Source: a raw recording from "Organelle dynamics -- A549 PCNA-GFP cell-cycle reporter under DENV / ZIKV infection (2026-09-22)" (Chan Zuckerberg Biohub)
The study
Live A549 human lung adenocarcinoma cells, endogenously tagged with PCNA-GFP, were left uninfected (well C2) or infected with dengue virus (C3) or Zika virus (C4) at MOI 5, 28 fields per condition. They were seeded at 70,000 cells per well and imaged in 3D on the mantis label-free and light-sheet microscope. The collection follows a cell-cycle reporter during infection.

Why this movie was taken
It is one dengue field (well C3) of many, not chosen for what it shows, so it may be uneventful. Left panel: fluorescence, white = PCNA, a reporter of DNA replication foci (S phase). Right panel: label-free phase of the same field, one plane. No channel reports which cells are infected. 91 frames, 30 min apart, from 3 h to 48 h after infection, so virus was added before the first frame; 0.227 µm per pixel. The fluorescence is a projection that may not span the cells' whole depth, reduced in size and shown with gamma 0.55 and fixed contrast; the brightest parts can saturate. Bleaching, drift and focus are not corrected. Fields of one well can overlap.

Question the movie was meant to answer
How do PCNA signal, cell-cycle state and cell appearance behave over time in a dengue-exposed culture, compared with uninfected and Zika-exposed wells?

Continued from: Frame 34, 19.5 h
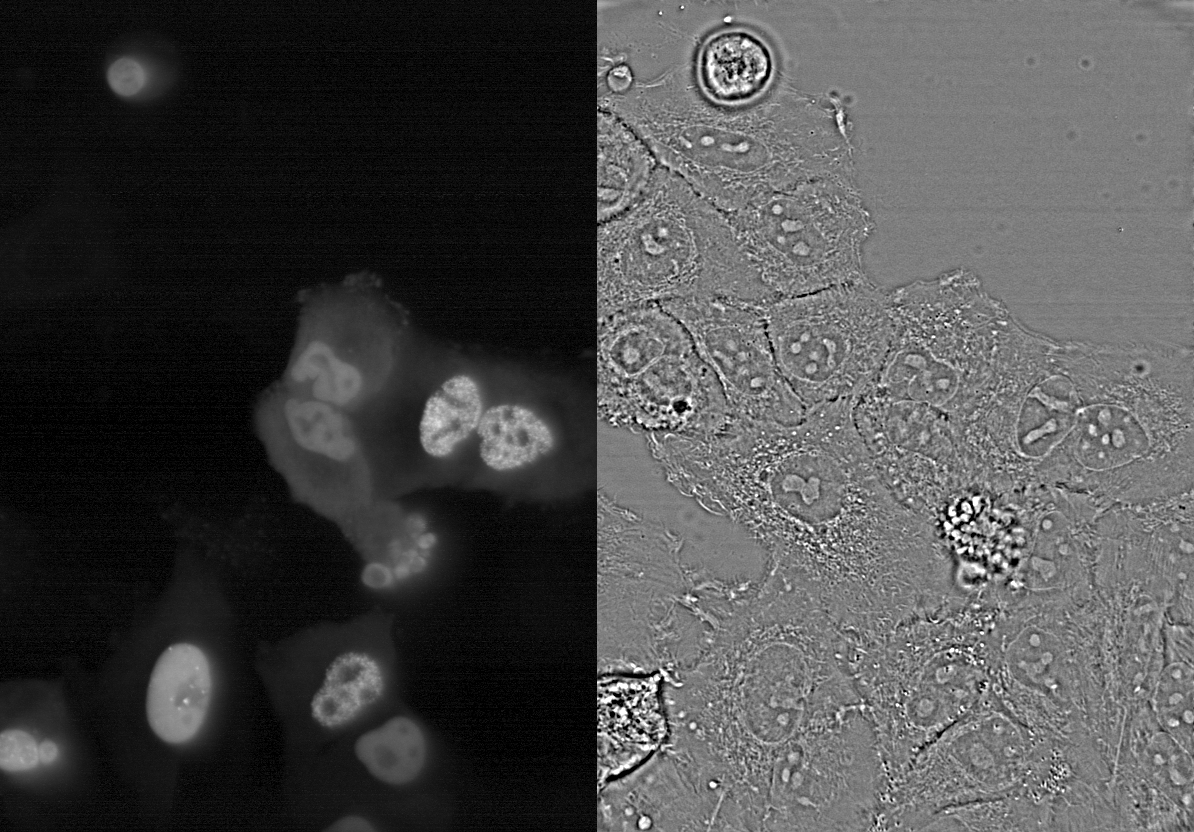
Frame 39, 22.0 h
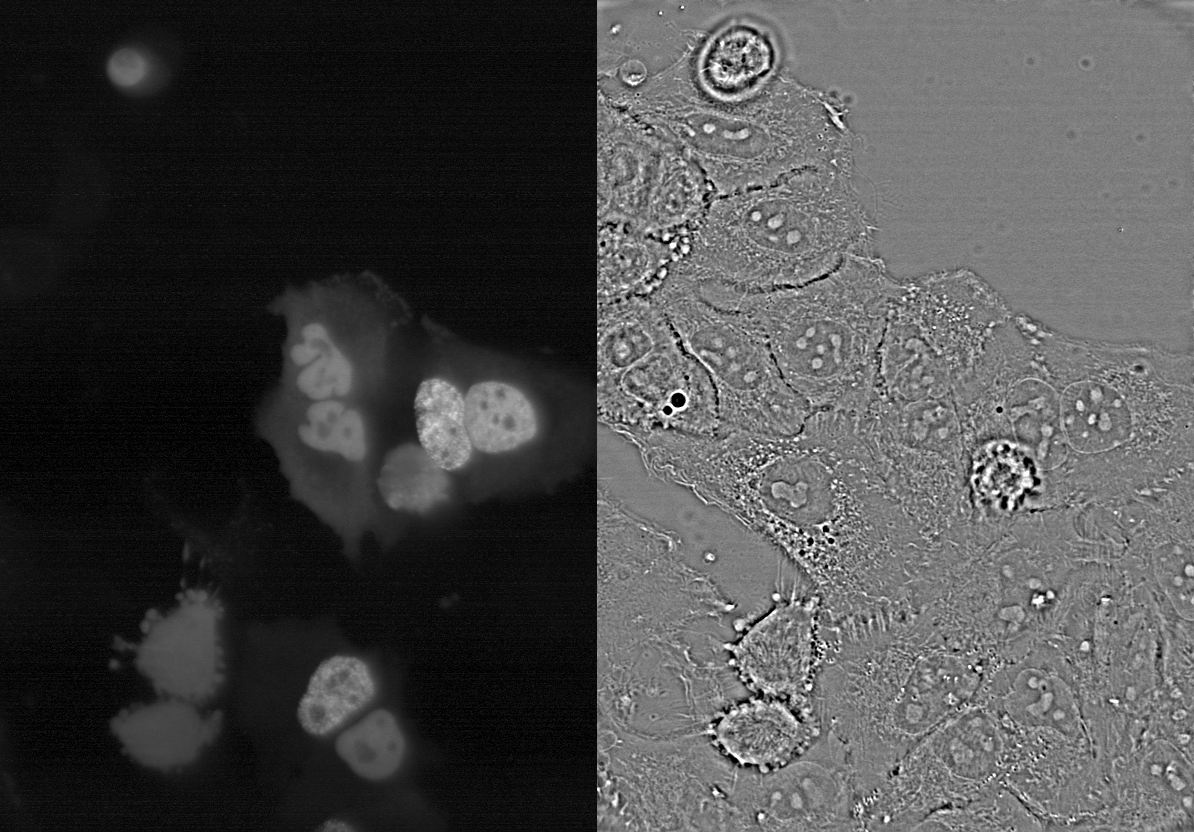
The cell that replicated its DNA from 6.5 h now completes division. Its last PCNA foci are gone by 20 h, and its nucleus stays intact through 21 h, giving a G2 of only 1 to 1.5 h. At 21.5 h PCNA fills a rounded cell on retraction fibres, with a faint dark band that may be the metaphase plate. By 22 h two blebbing daughters have separated, with PCNA still uniform and no nuclei visible. A PCNA-dim cell in the upper cluster also divides around 21.5 h.

The apoptotic cell's blebs draw into a compact, refractile body that still retains PCNA. One right-hand nucleus loses most of its foci by 22 h while its sister stays focal. Only about 5 h have passed since both entered S, and both were diffuse from birth until then, so an earlier start cannot explain it. Replication has probably stalled, or the foci have become too fine to resolve. The lower nucleus keeps its foci.

Perinuclear granules and dark droplets become prominent in a central PCNA-dim cell. They may be vacuoles or lipid droplets, but cannot be tied to dengue.

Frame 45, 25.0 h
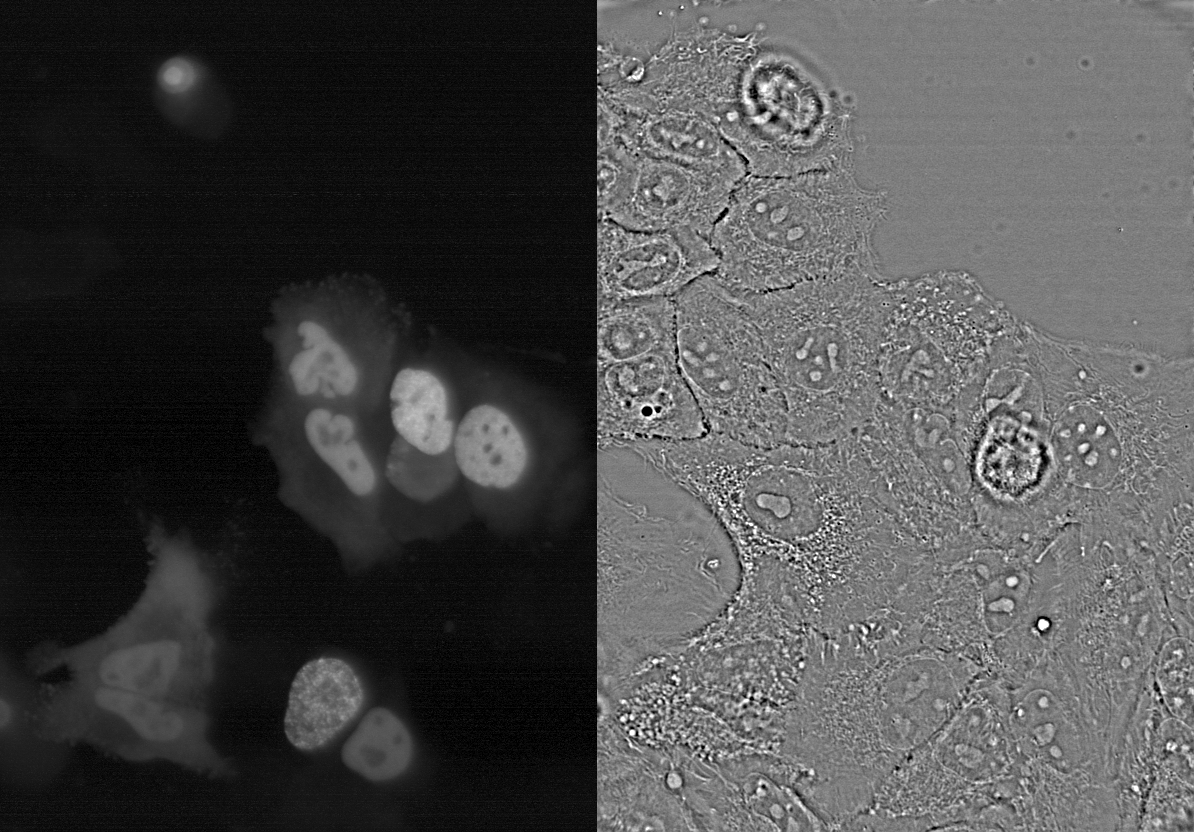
The newest daughters settle into G1 while two sisters lose their replication foci early. The pair that separated at 22 h flatten by 22.5 h and show faint nuclei soon after, as rebuilt envelopes allow PCNA import. By 25 h those nuclei have spread and enlarged but only modestly exceed the cytoplasm, so the pool is slow to re-concentrate. The older 16.5 h daughters hold stronger, diffuse nuclear PCNA in deeply lobed nuclei, without S-phase foci.

At right, the still-focal sister loses most of its foci between 22 and 23 h, about 6 h after entering S. Its sister, largely free of foci since 22 h, keeps a faint fine texture and has an intact nucleus 3 h later. The one cell timed from start to finish so far needed about 13 h of S, so neither is likely to have copied its whole genome. Slow or stalled replication fits at least as well as an early G2, and dengue cannot be implicated. The lower nucleus remains focal about 7 h into S; its sister stays diffuse, 22 h after birth.

PCNA fades in the apoptotic body. In the upper rounded cell it contracts to a smaller, brighter spot, consistent with nuclear condensation during death. The perinuclear granules persist in the central dim cell.

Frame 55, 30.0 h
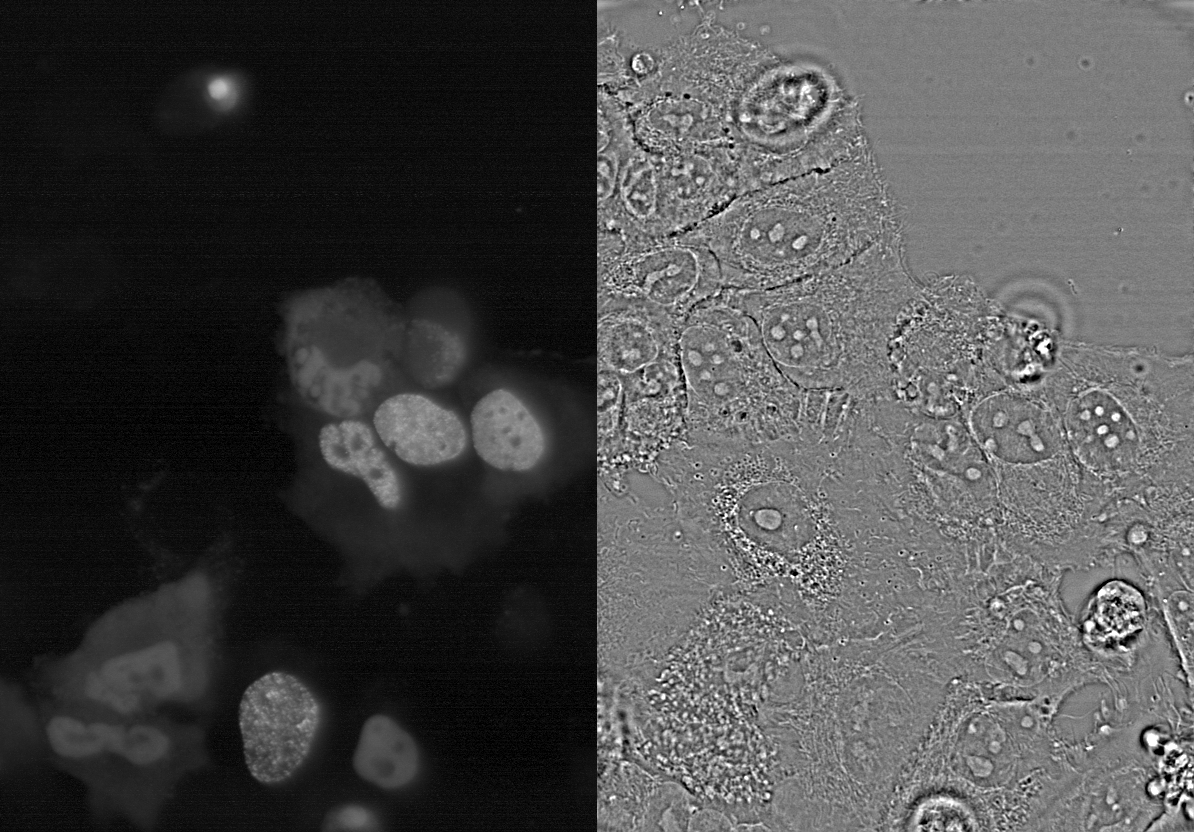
Sister cells now part ways at the G1/S boundary. Of the daughters born at 16.5 h, the lower loads PCNA into sharp foci by 26 h, after a G1 of about 9.5 h. Its sister stays without clear foci; its nucleus grows more folded and fainter while droplets build up around it, perhaps a sign of stress.

Deaths now reach PCNA-dim cells: the right edge turns into refractile blebs by 26.5 h, leaving condensed bodies. Dengue is a plausible contributor, but infection is unmarked. Division still goes on in the upper cluster, where a cell rounded at 28.5 h is two daughters by 29 h and flattening by 30 h.

The two right-hand sisters remain undivided 7 to 8 h after losing most foci, far longer than the 1 to 2 h from S exit to mitosis seen earlier. Because their focal period lasted only 5 to 6 h, an interrupted or very slow S phase is as likely as a prolonged G2. Both keep or regain a faint mottling while nucleoli stay sharp, which suggests low-level replication or repair. The lower nucleus, about 12 h into S, shows coarser foci; its sister remains diffuse. Neighbouring cells spread to close the gap at left.

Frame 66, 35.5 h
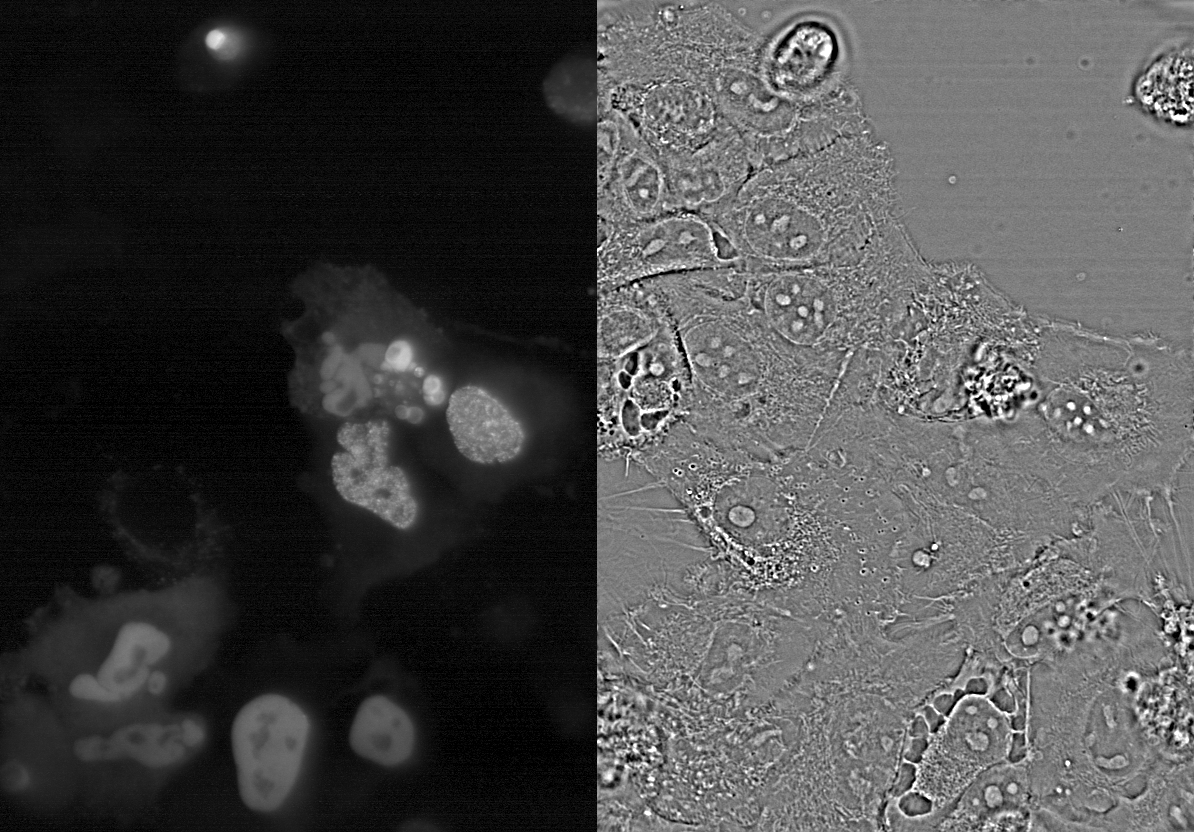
Two sister nuclei that had nearly lost their foci load PCNA again without dividing, and one of these cells then dies. Both right-hand nuclei are nearly diffuse at 31 h but finely focal by 33 to 33.5 h. That argues against simple prolonged G2. Their first focal period lasted only 5 to 6 h, so stalled and resumed replication is the simplest reading; re-replication or repair remains possible. By 34 h one has broken into bright PCNA-filled blebs over a rough, shrunken cell, as in apoptosis, while its sister stays focal.

The lower nucleus coarsens to late-S foci, then unloads its clamps between 34 and 34.5 h, ending about 16 h of replication. Its sister is still diffuse, with no replication in the 32 h since they were born. The lower 16.5 h daughter is still replicating. The daughters born at 22 h remain without foci 13.5 h later, with folded nuclei, suggesting a longer G1 than the 9 to 9.5 h seen in some earlier cells.

In lower-right PCNA-dim cells, droplets accumulate and large clear compartments ring one cell, either vacuoles or retraction gaps. A similar change appears in the upper cluster. Dengue stress is plausible but unproven.

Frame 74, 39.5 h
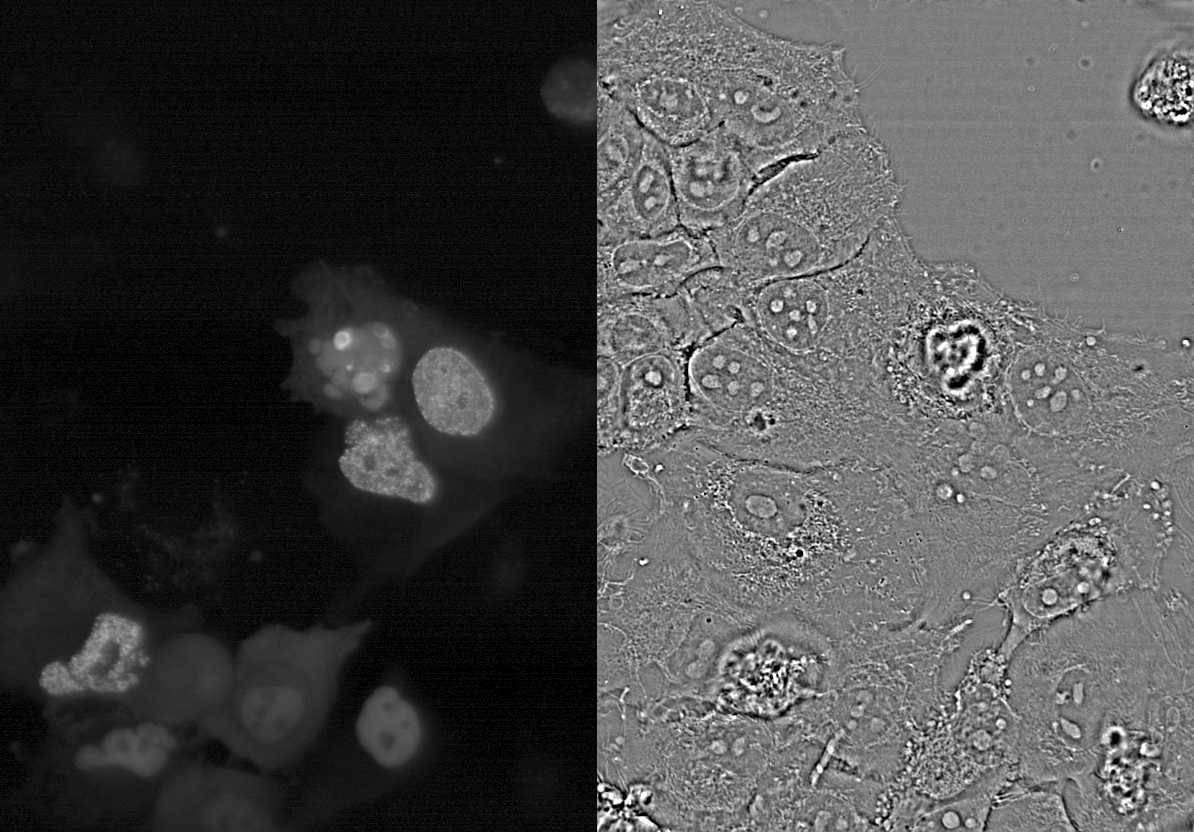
Cycling and dying continue side by side. The lower cell that finished replicating by 34.5 h keeps an intact nucleus until 37 h. By 37.5 h it has rounded onto retraction fibres, and its PCNA fills the cell apart from a faint dark band, probably the metaphase plate. By 38 h it is two daughters, one spreading inward and the other at the field edge, and by 39 to 39.5 h PCNA outlines faint new nuclei in both. G2 lasted about 2.5 to 3 h. Its own sister, born with it near 3 h, still has not entered S.

One daughter born at 22 h abruptly loads PCNA into bright foci at 38 h, after a G1 of about 16 h; its sister remains without clear foci. The lower 16.5 h daughter and the right-hand nucleus are still focal.

PCNA-filled fragments of the apoptotic cell gather against or over the folded-nucleus neighbour, perhaps being engulfed. The upper dead cell fades and disappears by 39 h, probably detaching. A rounded body with PCNA clumps at 38 h is gone by 39 h, so it is probably a loose dead cell. Another round, rough body, already present before the 37.5 h mitosis, sits beside the daughters and is probably also a dead cell.

The clear compartments around the PCNA-dim cells mostly close by 37 h, favouring intercellular gaps over vacuoles.

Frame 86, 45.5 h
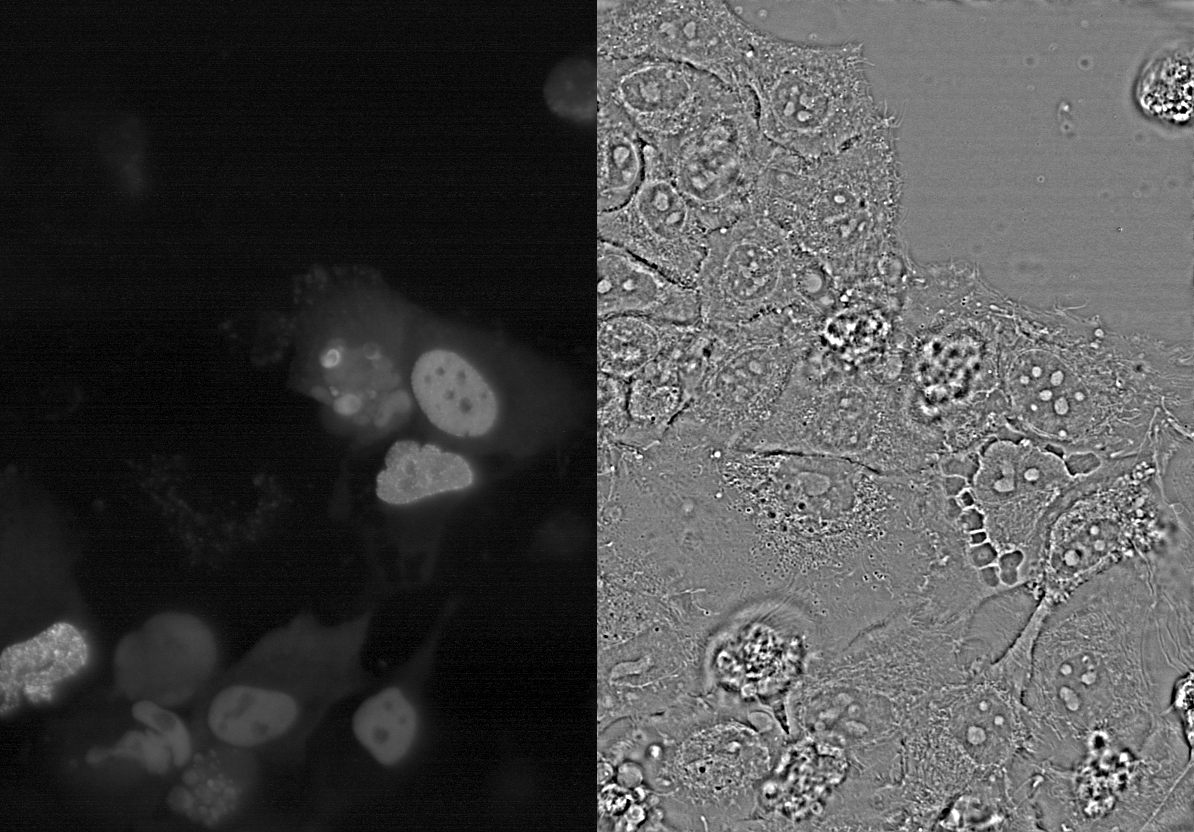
Division and death continue together among the PCNA-dim cells. In the upper cluster, one cell fills with vacuole-like droplets by 40.5 h, pulls away from its neighbours and collapses into refractile blebs by 42.5 h. Dengue-induced death is plausible, but other stress could do the same. Beside it, a cell rounded onto retraction fibres at 43.5 h has flattened, probably as two daughters, by 44.5 h. Another pair is rounded then and spreading by 45.5 h.

The right-hand nucleus unloads its clamps between 40.5 and 41.5 h, ending its second focal period, yet remains undivided. The lower 16.5 h daughter is still focal after about 19 h, suggesting slow or stalled replication, although its foci weaken from about 43 h. Its edge retracts by 41.5 h, leaving a persistent row of gaps bridged by thin attachments.

The spreading daughter of the 37.5 h mitosis enlarges its nucleus and re-concentrates PCNA, staying diffuse in G1. The round, rough body beside it never flattens and shows no distinct nucleus; it was there before that mitosis, so it is not the sister but probably a dead cell resting on the layer.

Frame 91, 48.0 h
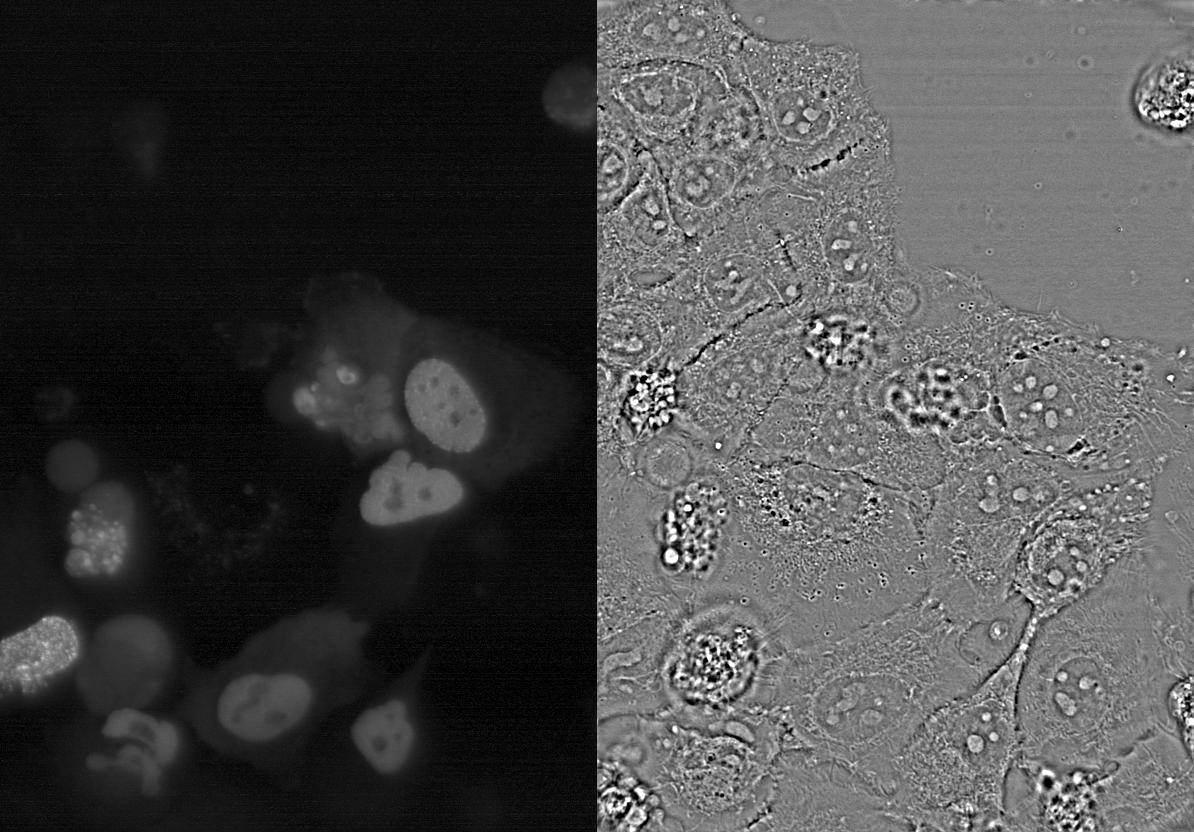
The slow replicator finally leaves S phase as the recording ends, while the undivided right-hand nucleus loads PCNA for a third time. In the lower 16.5 h daughter, fine PCNA foci persist to 47.5 h, then become diffuse by 48 h as clamps unload. About 22 h in S, against roughly 13 to 16 h in others here, suggests replication stress, of unknown cause. Its cell respreads, closing the row of gaps by about 47 h, so that retraction was reversible. Small buds now protrude from the nucleus. In the right-hand nucleus, diffuse and smooth until 45.5 h, faint fine foci appear from 46 h and persist to 48 h without an intervening division, which suggests repair or renewed, incomplete replication.

The left-edge nucleus stays focal, 10 h into S, while the 37.5 h mitosis daughter remains diffuse, in G1. One of the sisters born near 3 h has stayed diffuse for all 45 h, so it is probably quiescent.

A PCNA-dim cell at the edge of the upper cluster contracts at 46.5 h and is a rough, refractile body by 47 h, probably dying. The body with PCNA clumps moves from cell to cell after 47 h, confirming that it is loose and dead.

By 48 h cycling and death coexist; attributing either to dengue requires the uninfected wells and an infection marker.

